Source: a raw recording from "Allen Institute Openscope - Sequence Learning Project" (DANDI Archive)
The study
Head-fixed mice passively watch three 2 s greyscale natural movie clips (A, B, C) while two-photon microscopy images four visual cortical areas at two depths each. Random-order sessions come before and after training in the fixed order A-B-C. The study asks whether cortical neurons come to predict a learned sequence, and whether this is common to several areas.

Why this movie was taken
It is one recording of many, not chosen for what it shows. It covers repeats 252-262 of 500, 25 min into a training session; one earlier training session is on record. The awake female mouse (687158, 128 days, Cux2-CreERT2;Camk2a-tTA;Ai93) has GCaMP6f in upper-layer excitatory neurons, brighter when a cell fires. The plane is in lateromedial visual cortex (LM), 264 µm deep. Left: fluorescence. Right: increase over each pixel's clip median (dF/F, black 0%, white +35%); decreases are not shown, and flickering speckle is noise. The 142 frames span 59.32 s, about 0.42 s apart, each averaging 4 raw frames; pixels are 1.21 µm. Clip C is playing at 0 s; A starts at 0.8 s, B at 2.8 s, C at 4.8 s, then the cycle repeats about every 6 s without gaps. Recorded running speed is 0 throughout. The images are motion-corrected, cropped, shrunk and smoothed; bleaching is uncorrected.

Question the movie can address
Which cells, if any, change in brightness during the clip, when, and is there any relation to the clip sequence?

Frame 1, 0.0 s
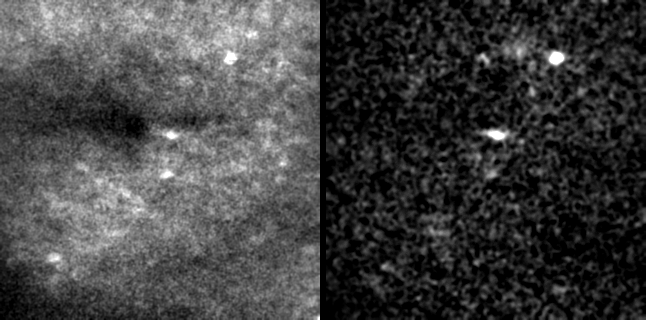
These are excitatory neurons of LM, a higher visual area that receives much of its input from primary visual cortex, in a mouse that is awake but not running. When such a neuron fires, calcium enters through voltage-gated channels and binds GCaMP6f, which brightens within a few hundred milliseconds and fades over roughly a second, so each 0.42 s frame reports recent spiking rather than single spikes. The diffuse glow around the cells is probably neuropil, the mesh of dendrites and axons, plus out-of-focus tissue; the dark band across it is probably the shadow of a blood vessel. The repeating A-B-C cycle lets us ask whether a cell fires at a fixed clip, as a visual response or a learned prediction would require, or at unrelated times.

Activity is sparse now, during the end of clip C. Two structures stand well above their medians: a compact, soma-like cell on one side of the vessel and an elongated one at its edge, perhaps a soma cut off-centre or a process. A third, just beyond the elongated one, is bright but only weakly raised, and a bright spot farther away shows no clear rise, so high fluorescence alone does not mean firing. One frame cannot link either active cell to clip C.

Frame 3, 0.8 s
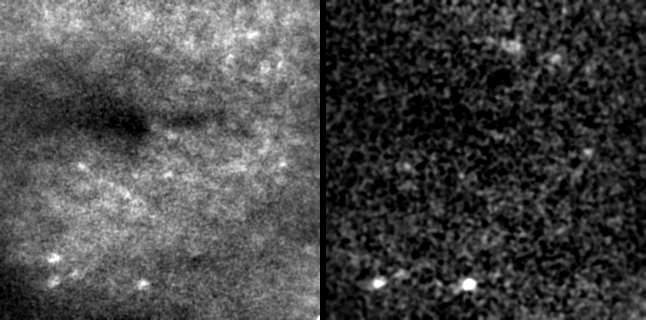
The active set has turned over around the switch from clip C to clip A. Both structures that were raised at the start had weakened by 0.4 s but still stood out. Now the elongated one is back near its median and the compact soma keeps only a trace, the decline expected when firing stops or drops and calcium is pumped out and leaves GCaMP6f.

Two other compact, soma-like cells, far across the vessel from that soma, have meanwhile gone from no clear rise to strongly raised within one frame step, so they probably fired a brief burst. Their neighbour, the steady bright spot, still shows no rise, which argues against a general brightening of that region.

The two cells rise together right at the onset of A, but this frame averages several raw frames, so a response to A's first images, late firing to C, anticipation of A and chance all remain possible. The next A onset, near 6.8 s, is the first test.

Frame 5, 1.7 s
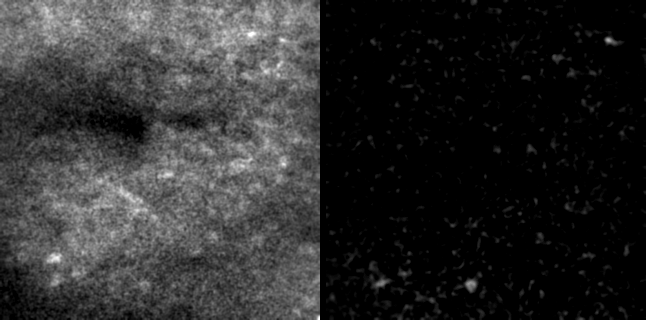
The two cells that rose at the onset of A have now largely faded. Both were still clearly raised at 1.3 s and are weak by 1.7 s, as expected if a short burst ended and calcium was cleared. Part of that drop is not theirs: the whole field fell below its median in the last frame step, so nearly all background vanished from the dF/F. A slight axial shift of the brain or a dip in shared neuropil activity could do this; the frames cannot say which, so the cells' true decay is uncertain.

About 0.4 s into A, a second small group became active across the vessel from that pair: a brief, compact spot and a brighter, elongated structure, perhaps a process or an off-centre soma. Only the elongated one stays clearly raised, despite the field-wide drop. Different cells are therefore active at successive moments of A, which could reflect different images in the clip or unrelated firing; later repeats must decide.

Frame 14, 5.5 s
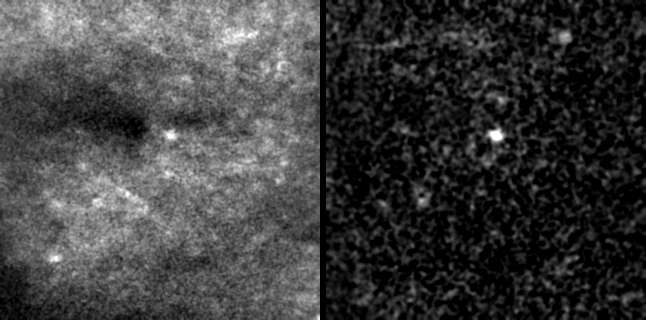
A single LM neuron beside the vessel fired a strong burst about 0.7 s into clip C. It showed no clear rise at 5.0 s, yet by 5.5 s it is the strongest local increase in the field. So steep a jump in one compact spot points to a rapid volley of spikes, well above the milder rise of the surrounding tissue. It lies where the elongated structure was raised at 0.0 s, 1.2 s into the previous C, so this is probably the same cell, active in the middle of both C clips.

Before this, the cells active during A had faded by 2.5 s, and few cells fired across the switch to B. About 0.6 s into B, a cell beside the thin oblique process, probably a dendrite, rose briefly. It rises weakly again now, as a faint ring, perhaps cytoplasmic GCaMP6f around a darker nucleus. This second cell's activity in B and C argues against strict preference for one clip.

The field-wide dip lasted through 2.9 s, and the background has since recovered unevenly, so weak rises remain doubtful. The burst beside the vessel needs a third match near 11.5 s to support tuning to C.

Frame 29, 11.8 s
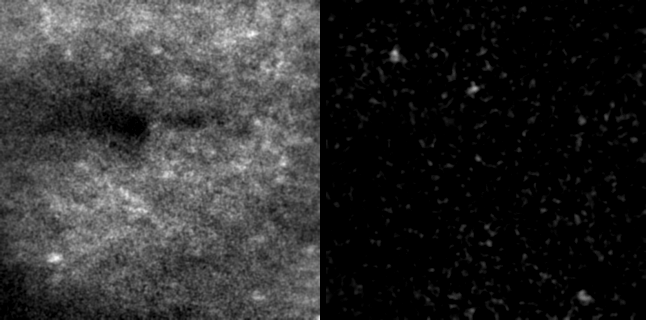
The neuron beside the vessel is not strictly locked to clip C. It was brighter still at 5.9 s, 1.1 s into C, when several other cells fired with it, and then faded to background by about 7.1 s. It rose again, less strongly, at 8.4 s, 1.6 s into A. Now, 1.0 s into C, it shows no rise, nor did it at 11.4 s. Activity in two of three C clips and once in A fits an unreliable preference for C or spontaneous firing better than a fixed reply.

The pair that rose at the onset of A does not return. However, a cell that was briefly raised 0.5 s into the first A rises at the same place at 7.1 s, 0.3-0.4 s into the second, a possible early-A response. Two more cells fired 0.8 s into that A.

LM's strongest burst since then came at 11.4 s, 0.6 s into C, from a cell across the vessel. It had been weakly raised late in B, so it probably fired a volley after milder spiking, and it keeps only a trace now. Two other weak rises accompany it. Two cycles cannot separate unreliable visual responses or prediction from chance.

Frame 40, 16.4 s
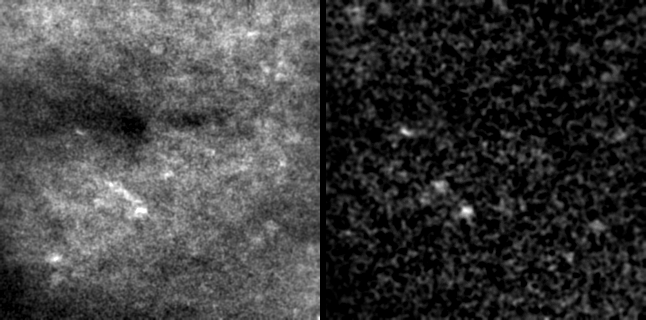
LM keeps firing in brief single-cell bursts, and a few places are now active again at similar moments. The three cells weakly raised at 11.8 s had faded by 12.6 s. About 0.7 s into A, a cell near the steady bright spot rose; it lies where one of the first A-onset pair did, so it is probably that cell firing later in the clip. Another cell raised then also fired 0.8 s into the previous A. At 14.3 s, 1.5 s into A, two distant cells fired strongly, one of them already rising at 13.9 s. One was still raised at 14.7 s and gone by 15.6 s, as GCaMP6f clears after a burst, while the other fell to a trace in one frame step.

At 15.6 s, 0.8 s into B, a cell beside the oblique process burst. It is at the place that rose 0.6 s into the first B, so a match near 21.6 s would support visual tuning.

That cell is quiet now. Instead the process brightens, with separate rises at its two ends. The lower end rose first, at 16.0 s, as a compact body with a darker centre, which favours a soma there over calcium spreading along one dendrite. No clip preference is established.

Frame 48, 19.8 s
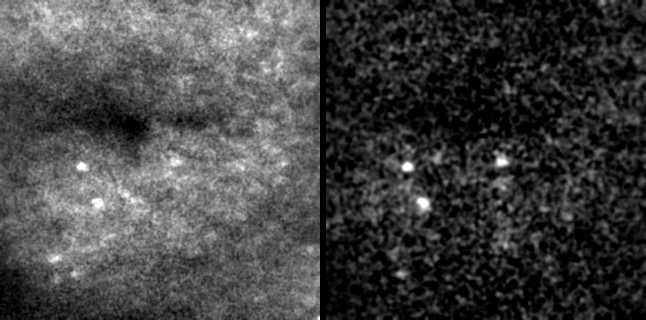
After a quiet clip C, LM fires two brief, largely separate cell groups early in A. A few cells rose around C's onset at 16.8 s, and little stood out later in C, with the field slightly below its median at 17.2-17.7 s. By 19.4 s, 0.6 s into A, three cells fired strongly, one with a dark centre suggesting a nucleus that largely excludes GCaMP6f. By 19.8 s these three are near background, apart from a trace in that cell, and three others have risen. GCaMP6f can clear quickly after few spikes, so short volleys in different cells would produce such a swap.

The dark-centred cell lies near the steady bright spot, but about 25 µm from the cell that rose 0.7 s into the previous A, so the two are different cells and neither yet repeats at one time in A. Its next test is near 25.4 s. One cell now strong is the cell beside the oblique process, which burst 0.8 s into B and was weakly raised early in the last C, so it is not A-specific.

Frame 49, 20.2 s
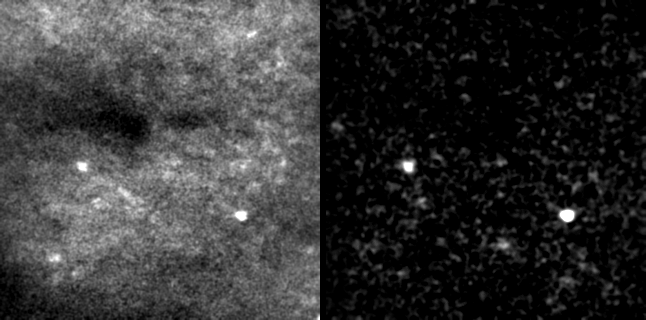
LM hands activity on again within clip A, but this time one cell spans the handover. Of the three neurons raised at 19.8 s, one is brighter still although the background has fallen back to about its median, so it probably kept firing or fired a larger burst. The nearest of the other two falls to a trace in one frame step, and the third to almost nothing. Fewer spikes followed by calcium clearance could explain this, with the background's fall making the drop look steeper.

Far from that group, a compact, soma-like cell goes from little or no rise to the strongest in the field, against the falling background, so it probably fired a rapid volley.

It is now 1.4 s into A. The previous A also had two distant cells active at 1.5 s, and the cell beside the vessel burst at 1.6 s into the A before that. None of those lies at a place active now, so late A has drawn different cells in three cycles rather than one repeating cell. A match near 26.2 s would be the first sign of tuning to late-A images.

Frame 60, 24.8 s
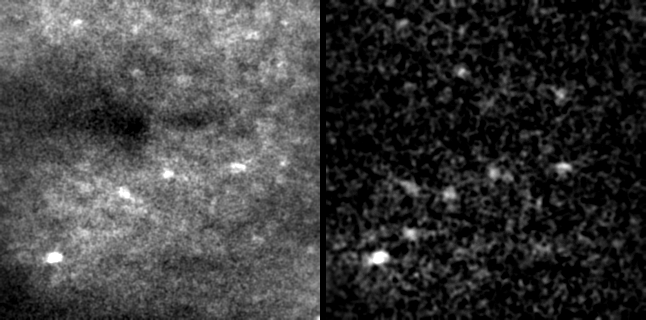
LM moves from near silence in clip C to broad co-activation at the C-to-A switch. At 24.0 s the field had dipped and no cell stood out; by 24.4 s, still in late C, the background had recovered and a few cells rose modestly. Now a persistently bright structure, probably the "steady bright spot", is strongly raised, so it is a responsive neuron after all, and several scattered cells rise more weakly. Shared synaptic drive or a change in arousal could recruit them together, but the raised background leaves the weakest doubtful. At the switch itself, late firing to C, anticipation of A and chance remain possible; 30.8 s is the next comparison.

The cell beside the oblique process missed its early-B test: it showed no clear rise at 21.4-21.9 s, though a dip could hide a weak one. What fired at 22.7 s, late in B, was a different structure, the upper stretch of the process itself, which faded by 23.6 s and is weakly raised again now. The process's lower end stayed quiet, so the two ends can act separately. The strong late-A cell was down to about two fifths of its peak by 21.0 s, as calcium cleared.

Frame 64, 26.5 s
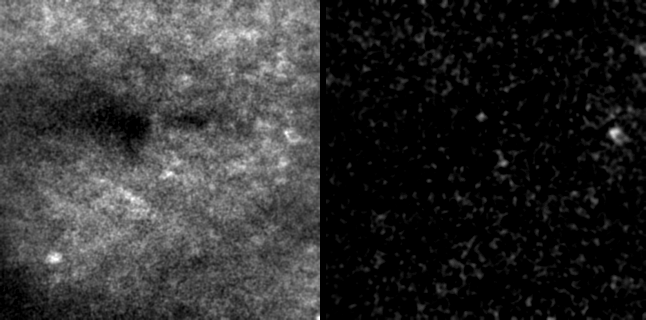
LM's broad co-activation at the C-to-A switch lasts only about one frame step, then single cells and a close pair take turns again. By 25.2 s the steady bright spot and its neighbour were the clearest cells still raised, and both were near background by 25.7 s, as expected once firing drops and calcium is cleared. The background's return to its median by 25.2 s exaggerates the other cells' loss. The neighbour is not the dark-centred cell that fired 0.6 s into the previous A; that one missed its test.

At 26.1 s, 1.3 s into A, two close structures near the vessel rose sharply, perhaps neighbouring neurons or two edges of one soma. They lie where a cell fired 1.0 s into the previous A and were already weakly raised at 25.7 s, so this is probably a repeat across two A clips, about 1 s in. They have now fallen to a trace, while the background dips.

Against that dip, a distant cell fires strongly at 1.7 s, its darker centre suggesting a nucleus. Late A has now held strong bursts in four successive cycles, mostly from different cells, so population recruitment looks more consistent than any single cell.

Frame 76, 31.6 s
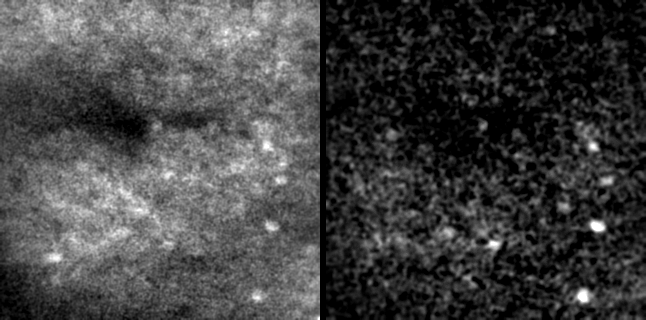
LM again recruits a group of cells early in clip A, but the C-to-A switch itself is quiet this time. At 30.7 s no cell stands out, so the broad co-activation at 24.8 s has not repeated, which weakens a reliable anticipation of A. At 31.1 s, 0.3 s into A, a few scattered cells rise moderately. By 31.6 s, 0.8 s into A, two compact, soma-like cells have risen strongly and several others more weakly. The neuropil on their side of the vessel has risen too, so shared synaptic input is plausible and the faintest cells are doubtful. The steady bright spot shows no clear rise.

Earlier, 1.4 s into B, two cells were the strongest in the field, one of them near the vessel. The other, farther off and already firing 1.0 s into B, lies where a cell rose 1.4 s into the first B and about 1.2 s into the third, so it may be an unreliable late-B responder. By 29.0 s the vessel-side one kept a small remnant and the others had faded to background, as calcium cleared. C brought only modest rises. Early A may recruit more cells, but the two strongest now do not match strong early-A cells of earlier cycles.

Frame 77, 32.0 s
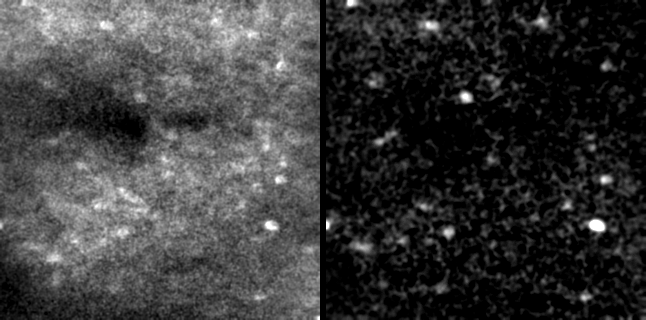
LM replaces much of its early-A group within one frame step, 1.2 s into clip A, while one neuron carries on firing. Of the two strongest cells, one is now brighter still, so it probably kept spiking, and the other has dropped to a weak remnant. A third compact rise and a weaker one have vanished, as expected after few spikes once calcium clears.

Meanwhile a soma-like cell near the vessel goes from no clear rise to strongly raised, and several scattered cells join more weakly, including some far across the vessel. They rise while the neuropil falls back, so these are cell-specific bursts rather than general brightening. A small axial shift could contribute to the swap, but two cells stay raised in place, which argues against a complete change of plane.

A similar handover came about 1 s into A at 19.8 s. Changing images in A could drive both, but matching cells are unconfirmed, and such turnover also occurs in other clips.

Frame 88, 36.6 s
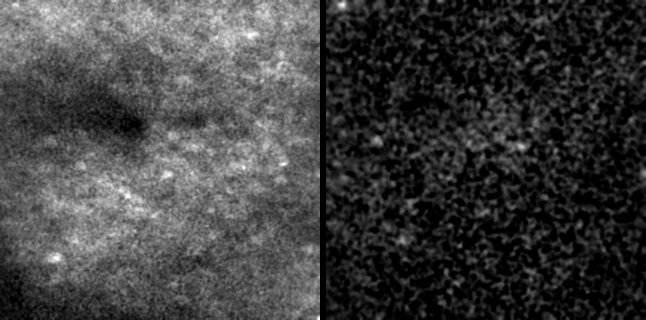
LM ends its early-A activity with one more handover, then falls nearly silent and stays sparse through B and C. At 32.4 s, 1.6 s into A, two further cells fired strongly against a deepening dip. At 32.8 s, as B begins, the strongest A cell keeps only a trace and the others are nearly gone. The field-wide dip lasts through 33.2-33.7 s and hides any weak response in early B. The background has stood lower late in A and early in B than early in A in all six cycles so far, which points to neuropil activity that follows the clips. It recovers by 34.5 s, yet late B and the B-to-C switch bring only modest rises.

About 0.9-1.3 s into C, a cell near one corner and then a distant cell fire strongly, and a structure near the vessel brightens with a partial ring. It lies where the vessel-side neuron fired 1.2 and 0.7-1.1 s into the first two C clips, a third mid-C rise at this place. By 36.6 s the distant cell has faded to a remnant and the vessel-side structure has sunk into the background.

A should start in about 0.3 s, but no strong burst precedes it, as at 24.0 and 30.7 s, and here no dip explains it. Group anticipation of A is not evident.

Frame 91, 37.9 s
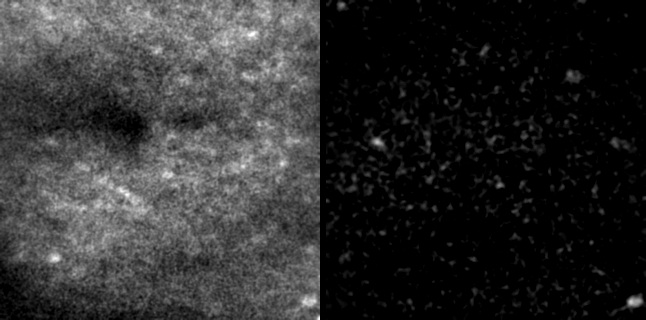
LM answers the C-to-A switch with a sudden group burst, then hands off to other cells. By 37.0 s, about 0.1 s into A, two soma-like cells across the vessel go from no clear rise to very strong, probably through rapid volleys, while a few others rise more weakly. One of the two lies where a cell rose 0.5 and 0.3-0.4 s into the first two A clips, so it is a candidate early-A neuron, responsive but unreliable. Both strong cells then fade to traces at 37.9 s, one more slowly, as calcium clears; a field-wide dip exaggerates the loss.

A cell near the field's edge also rises and stays raised at 37.4 s. It fired at 32.4 s, 1.6 s into the previous A, so it is active in A at more than one time.

By 37.9 s, a cell at the field's far corner fires strongly against the dip. Another, which still held residual calcium late in C, brightens again, so it is not A-specific. Response to A's first images fits the recurring cell best, but frame averaging cannot exclude anticipation just before the switch.

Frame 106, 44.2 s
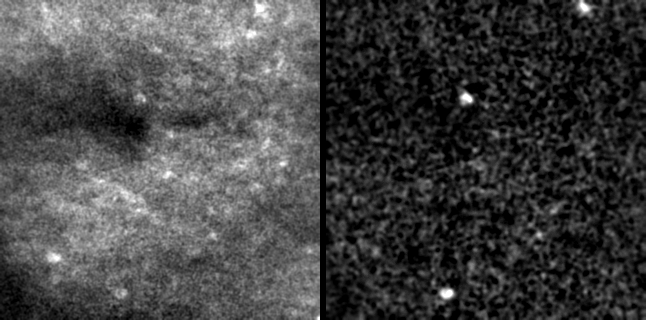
LM again reaches strong, sparse bursting in clip A, and several of the cells are ones that fired at this stage before. At 43.3 s, 0.4 s into A, two neighbouring cells rose. One is the recurring early-A cell of 1.3, 7.1 and 37.0 s; the other lies where a cell rose 0.7 s into the third A. The group burst at 37.0 s otherwise does not recur. By 43.8 s the cell at the vessel's edge fired strongly, and by 44.2 s, 1.3 s into A, three widely separated neurons are raised, in two of them as ring-like somata. The vessel-edge cell fired 1.2 s into the A at 32.0 s, and the one far across the vessel 1.1-1.5 s into the A at 13.9-14.3 s. These repeats favour unreliable tuning to images about 1 s into A; 50.2 s is the next test.

Earlier, a cell fired 1.1 s into B and stayed weakly raised to 41.2 s, which suggests continued spiking, while another burst strongly 0.7 s into C and fell to a trace within one frame step.

At 42.5 s, 0.4 s before A, another neuron fired a strong volley. A weaker rise occurred at the same place at 6.3 s, also about 0.4-0.5 s before A. Late-C images or anticipation could drive it.

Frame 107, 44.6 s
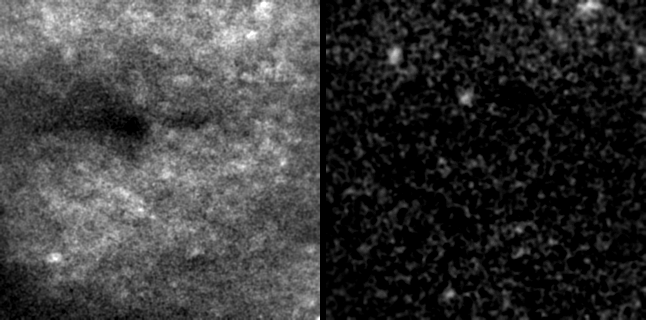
LM's late-A burst is already ending, 1.7 s into clip A. All three widely separated neurons have dropped: the vessel-edge cell, strongest at 43.8 s, and the one opposite it, far from the vessel, to small remnants, and the one at the field's edge to a weaker, broader patch. Their ring-like outlines have faded from the fluorescence too. Brief volleys followed by calcium clearance would explain this.

Part of the drop belongs to the surrounding tissue. The background on one side of the vessel has fallen from about 5% above its median almost to the median, while the far side still stands about 3% above. The fine structure of the tissue matches its average image as well as before, so a regional fall in neuropil activity is more likely than a change of imaging plane.

Across the vessel, one other cell rises moderately and another faintly at the edge. The first stands where a cell was weakly raised in two earlier C clips, so it is not A-specific; the second is doubtful.

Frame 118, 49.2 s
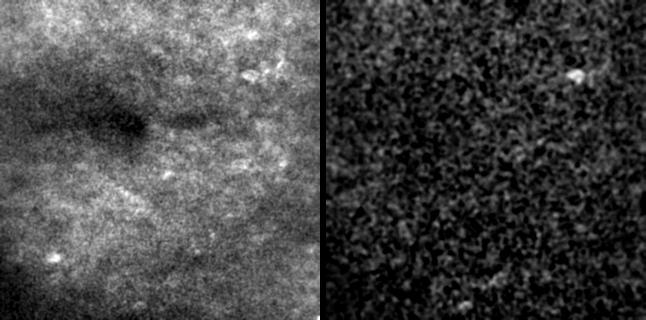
LM carries its activity through B and C in a tight cluster of neurons rather than across the field. About 0.6 s into B, a cell far from the vessel fired a strong burst against a field-wide dip and was gone by 46.3 s; it had fired 0.7 s into the previous C, so it is not B-specific. From 45.8 s, 1.0 s into B, a soma-like cell across the vessel became strong, at the place that fired 1.1 s into the previous B. Its immediate neighbour then fired very strongly 0.2 s into C. At 47.5 s both were intense, but by 48.4 s the neighbour was a trace while the first stayed raised. Their different time courses suggest two cells with overlapping bursts, although branches of one dendrite are not excluded.

Now, 0.3 s into A, the pair is near background and a third structure alongside is raised. It is the cell that rose 0.1-0.5 s into A at 1.3, 7.1, 37.0 and 43.3 s, so this is its fifth early-A response in nine cycles. That regularity favours visual drive over chance turns within the cluster. A late-C burst near the field's edge has shrunk to a remnant, and the late-C cell of 42.5 s rose weakly at 48.4 s. The background has risen broadly, but no other strong A-onset cell is evident.

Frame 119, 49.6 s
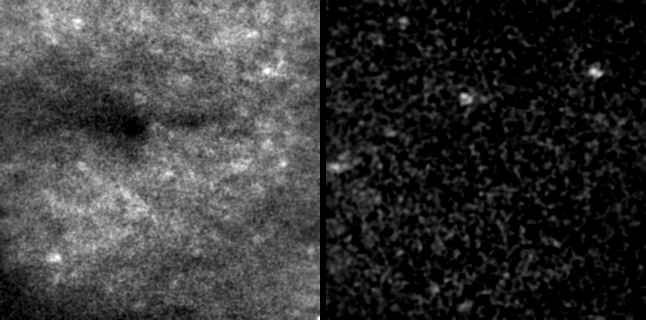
LM keeps activity within the same tight cluster while a neuron elsewhere joins, 0.7 s into clip A. The recurring early-A structure raised at 49.2 s falls to background within one frame step, and a compact neighbour goes from a faint rise to strong. Steady bright landmarks stay in place, so this is not one cell sliding sideways. The riser is at the place of the cell that fired from B through C, so it has probably resumed firing and is not selective for one clip; shared local input could drive such turns.

At the vessel's edge, a soma-like cell rises from no clear signal, probably with a short volley. It is at the place that burst 0.9 s into the last A and 1.2 s into the A at 32.0 s, so three A clips now hold a burst there at nearly the same moment. That favours unreliable tuning to images about 1 s into A.

The background falls again, more on the cluster's side than on the opposite side, where weak rises remain doubtful. Two compact rises against this fall favour real firing.

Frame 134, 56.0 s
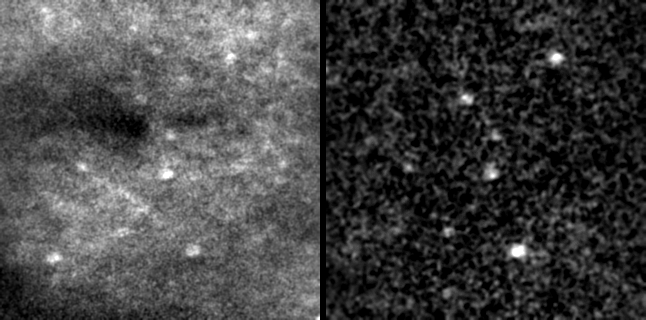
LM returns to strong, scattered firing 1.1 s into clip A, and some of it recurs in place. The vessel-edge cell is raised for the fourth time at 0.7-1.3 s into an A clip. A distant cell, now intense, rose weakly at the same place 1.1 s into the last A. The recurring early-A cell of the cluster was raised at 55.1 s, 0.2 s in, its sixth such response. Across the vessel a strong cell fires where a soma was raised late in C at the very start. Repeats this close in time favour unreliable visual tuning over pure chance.

B was not silent: two cells fired around 1.3 s in, and at 52.6-53.0 s a thin, elongated structure near the steady bright spot was intense, then faded within a second. That decay fits calcium in a process lying in the plane.

Then, 0.9 s into C, the soma-like cell beside the vessel fired a strong volley with a weaker neighbour, and fell to a trace by 54.7 s as calcium cleared. It is the place active in mid-C at 0.0, 5.5 and 35.8 s, so a preference for C is plausible. It is weakly raised again now, so it is not strictly C-specific. No anticipatory group appeared just before A.

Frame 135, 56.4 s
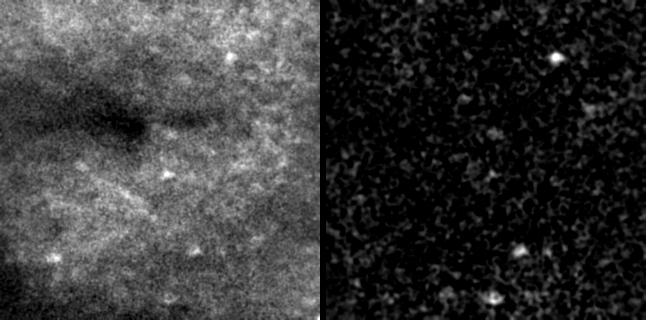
LM hands off again late in clip A, 1.5 s in: most of the active group fades, one neuron holds and a new one joins. Of the two strongest cells, the one across the vessel, which also fired at 0.0 s late in C, stays at least as bright, so it probably kept spiking. The other is smaller but still clearly raised. The vessel-edge cell drops to a faint trace and the weakest cells disappear, as expected after few spikes. The background falls too, which exaggerates these losses, but the tissue's fine structure is unchanged, so a change of imaging plane is unlikely to explain them.

Against that fall, a cell near the field's edge goes from no clear rise to strong. Its fluorescence forms a small ring, suggesting a soma whose nucleus largely excludes GCaMP6f, so a brief volley is likely. It lies apart from the ring-like or dark-centred cells that fired 1.7 s into A at 26.5 s and 1.3 s into A at 44.2 s, so it is a new late-A participant rather than a repeat.

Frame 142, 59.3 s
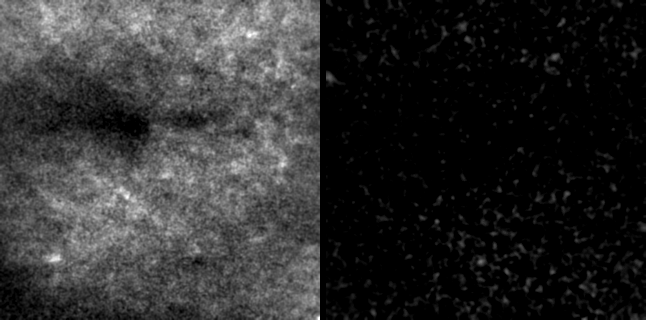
LM falls nearly silent at the A-to-B switch, then recruits a local cluster late in B. All late-A bursts had faded to at most weak remnants by 56.8 s, as the field dipped below its median. By 58.1 s, 1.2 s into B, the cell brightest at 56.4 s is intensely raised again at the same spot, so it probably fired a second volley; it also fired late in C at the start, so it responds in all three clips.

A neighbour rises with it. This is the early-A cell of six A clips, so it is not strictly A-specific. A thin streak rises too, where an elongated structure was active at 1.3 s, and fades by 58.9 s, so it may be a neuronal process. Shared local input could drive such neighbours. At 58.5 s a cell at the edge joins, and one that fired 1.4 s into B at 28.2 s. The main cell fades over about a second, fitting calcium clearance, to a faint ring at 59.3 s.

Over ten cycles no cell answers every time, but a few fire repeatedly at one moment: early A, about 1 s into A, or mid-C. The background was higher in early A than in late A and early B in all ten, so neuropil follows the clips more reliably than single cells do.

